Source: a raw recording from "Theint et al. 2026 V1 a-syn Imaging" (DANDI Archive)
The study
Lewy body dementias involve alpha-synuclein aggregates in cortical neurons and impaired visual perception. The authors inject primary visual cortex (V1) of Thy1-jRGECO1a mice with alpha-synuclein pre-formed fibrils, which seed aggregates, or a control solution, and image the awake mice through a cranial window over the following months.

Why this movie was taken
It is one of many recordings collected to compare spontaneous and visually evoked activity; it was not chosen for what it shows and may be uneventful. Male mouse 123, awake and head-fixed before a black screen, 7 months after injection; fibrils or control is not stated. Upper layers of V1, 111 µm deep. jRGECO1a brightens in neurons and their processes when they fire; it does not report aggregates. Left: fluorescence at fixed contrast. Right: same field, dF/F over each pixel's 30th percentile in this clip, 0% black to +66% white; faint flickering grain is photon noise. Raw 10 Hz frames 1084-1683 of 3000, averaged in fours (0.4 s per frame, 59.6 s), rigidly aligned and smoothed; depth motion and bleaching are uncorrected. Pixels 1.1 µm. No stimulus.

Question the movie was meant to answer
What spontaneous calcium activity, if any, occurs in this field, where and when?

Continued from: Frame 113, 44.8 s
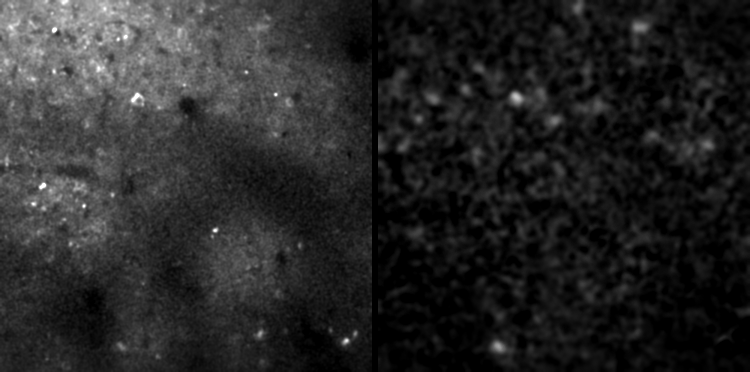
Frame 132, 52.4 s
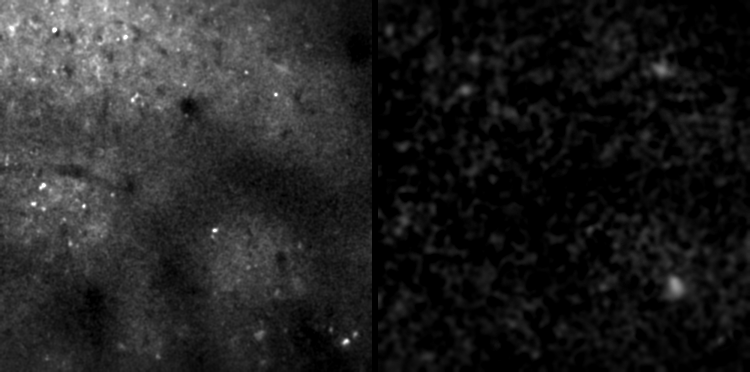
The lower-edge neuron pauses, fires strongly again and stops, while upper-field cells take separate turns. It is mostly quiet from 46.0 to 48.0 s, saturates again at 49.2 to 49.6 s and at 50.8 s, and is lost by 52.4 s, probably repeated spiking as intense as before. An upper far-side cell peaks at 46.0 s, fades and returns at 50.4 to 51.2 s, which suggests two bouts. At 48.8 s another upper cell shows as a rounded body in raw fluorescence although the tissue is dim, so a burst is likely.

The ring-shaped soma by the upper puncta fires twice more, peaking at 45.2 s and at 48.0 s, each time rising and fading over several frames. Its puncta and dark centre persist between bouts; only the cytoplasm between them brightens, as spike-driven calcium would do.

Neuropil rises about 7% above baseline at 50.8 to 51.2 s, including a diffuse lower-field patch that may reflect local input, and settles by 52.4 s. At 51.6 to 52.0 s the other lower-edge neuron, last active at 23 to 24 s, fires briefly, and a lower far-side soma is active from 52.0 s, probably newly firing.

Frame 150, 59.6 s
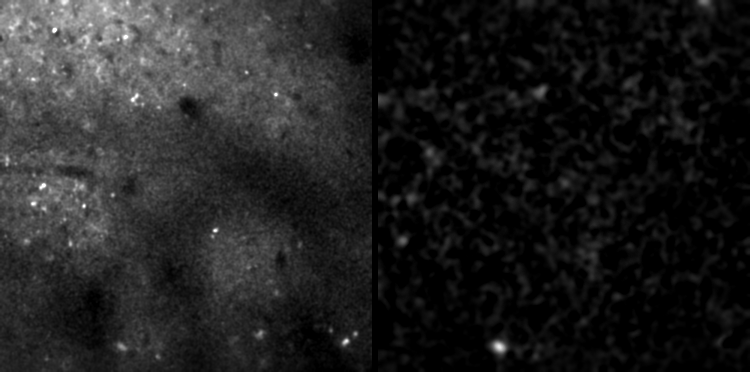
The lower-edge neuron fires again after its pause. It is faint at 53.6 s, saturates first at 55.2 s and then from 56.0 to 57.6 s. It does so before the nearby neuropil rises, so a spike burst is the clear explanation. It is nearly lost at 58.4 to 58.8 s, then bright again at 59.6 s, probably renewed spiking.

The most synchronous somatic event of this stretch comes at 56.4 s, when three upper neurons and one at the side edge flare within the same frame; one upper cell stays saturated through 56.8 s. Neuropil climbs with them to about 9% above baseline at 56.8 s while the puncta show no focus change, so shared input probably recruits them. Other cells follow: another upper soma and a side-edge cell light up at 57.2 s, and the upper one peaks at 57.6 s. By 58.4 s most have faded and another upper cell leads, which suggests partly separate spiking on top of the common drive.

Across the clip, spontaneous firing is sparse and staggered, with one repeatedly active lower-edge neuron, and it rides on field-wide neuropil swings that are larger in the first 25 s than later. Nothing here identifies the mouse's treatment.

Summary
In upper V1, spiking opens calcium channels, jRGECO1a brightens, and the signal fades within a few hundred milliseconds as pumps clear the calcium. With no stimulus, small and changing sets of neurons fired through recurrent circuits, thalamic input or arousal, which the movie cannot separate. Brief bursts appeared at 3.2, 6.8 and 15.6 s. A side-edge neuron fired in repeated bouts until about 28 s and weakly later. One lower-edge neuron fired at 0.8 and 3 to 5 s, was nearly silent, then was active with short pauses from 25.2 s until the end. A second lower-edge neuron fired at 12.4 to 14.0, 23.6 and 52.0 s. Upper-field cells took shorter, staggered turns, and several lit up together at 56.4 s.

Neuropil calcium swung across the whole field, from about 10% below its quiet level (9.2 s) to 17% above (4.0 and 6.8 s). The swings were large before 25 s and less than half as large afterwards. Calcium-insensitive puncta kept a steady contrast, varying about 3% and not following the swings, so depth motion and illumination changes are poor explanations. The falls are broadly compatible with the fast decay known for Thy1-jRGECO1a somata [PMC6181368]. Shared synaptic input, perhaps tied to arousal, is the likely cause.

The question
The movie answers it for this field. Spontaneous activity occurs throughout the minute in two forms. The first is sparse, staggered firing in somata along the upper and side edges, near the puncta cluster and at the lower edge, some with a dark nucleus in raw fluorescence (6.8, 15.6 and 42.4 s). The second is field-wide neuropil activity, strongest at 3.2 to 4.8 and 6.8 s, with rises at 12.0, 15.2, 18.0, 24.8, 51.2 and 56.8 s and lulls at 9.2, 17.2, 20.4 and 24.0 s. At 10.0 s it recovered on one side of a diagonal boundary first. Exact spike counts and the behavioural trigger are not available, and nothing here identifies fibril or control treatment.

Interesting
1. Near 25 s the active cells change. The lower-edge neuron is active in 16% of frames before 25 s and 83% after, while the side-edge neuron goes from 57% to 15%, and the neuropil swings shrink. A change in arousal could do this, or it could be coincidence; I am sure of the change, not of its cause. Pupil and running records, and longer recordings, would test it.

2. Two spots beside the puncta cluster, about 35 µm apart, light up together at 0.0, 7.2, 18.4, 24.8 and 30.8 s. Their signals correlate at 0.75 over the clip, far above time-shifted comparisons (at most 0.23). They are probably two parts of one neuron, or two cells sharing strong input. A z-stack or fast volumetric imaging would separate these.

3. An upper puncta group forms a ring around a dark, nucleus-sized centre throughout the clip, and the cytoplasm between the puncta brightens at 28.8, 42.4, 45.2 and 48.0 s. It is probably a firing neuron with lysosomal indicator packed around its nucleus; confidence is fairly high. Lysosomal and nuclear staining would test it.

4. A three-armed process flashes for under a second at 27.2 s beside an unchanged vessel. It is probably a dendritic branch with a calcium event of its own or one arriving from an unseen soma; confidence is moderate. Faster imaging along the arms would show where it starts.

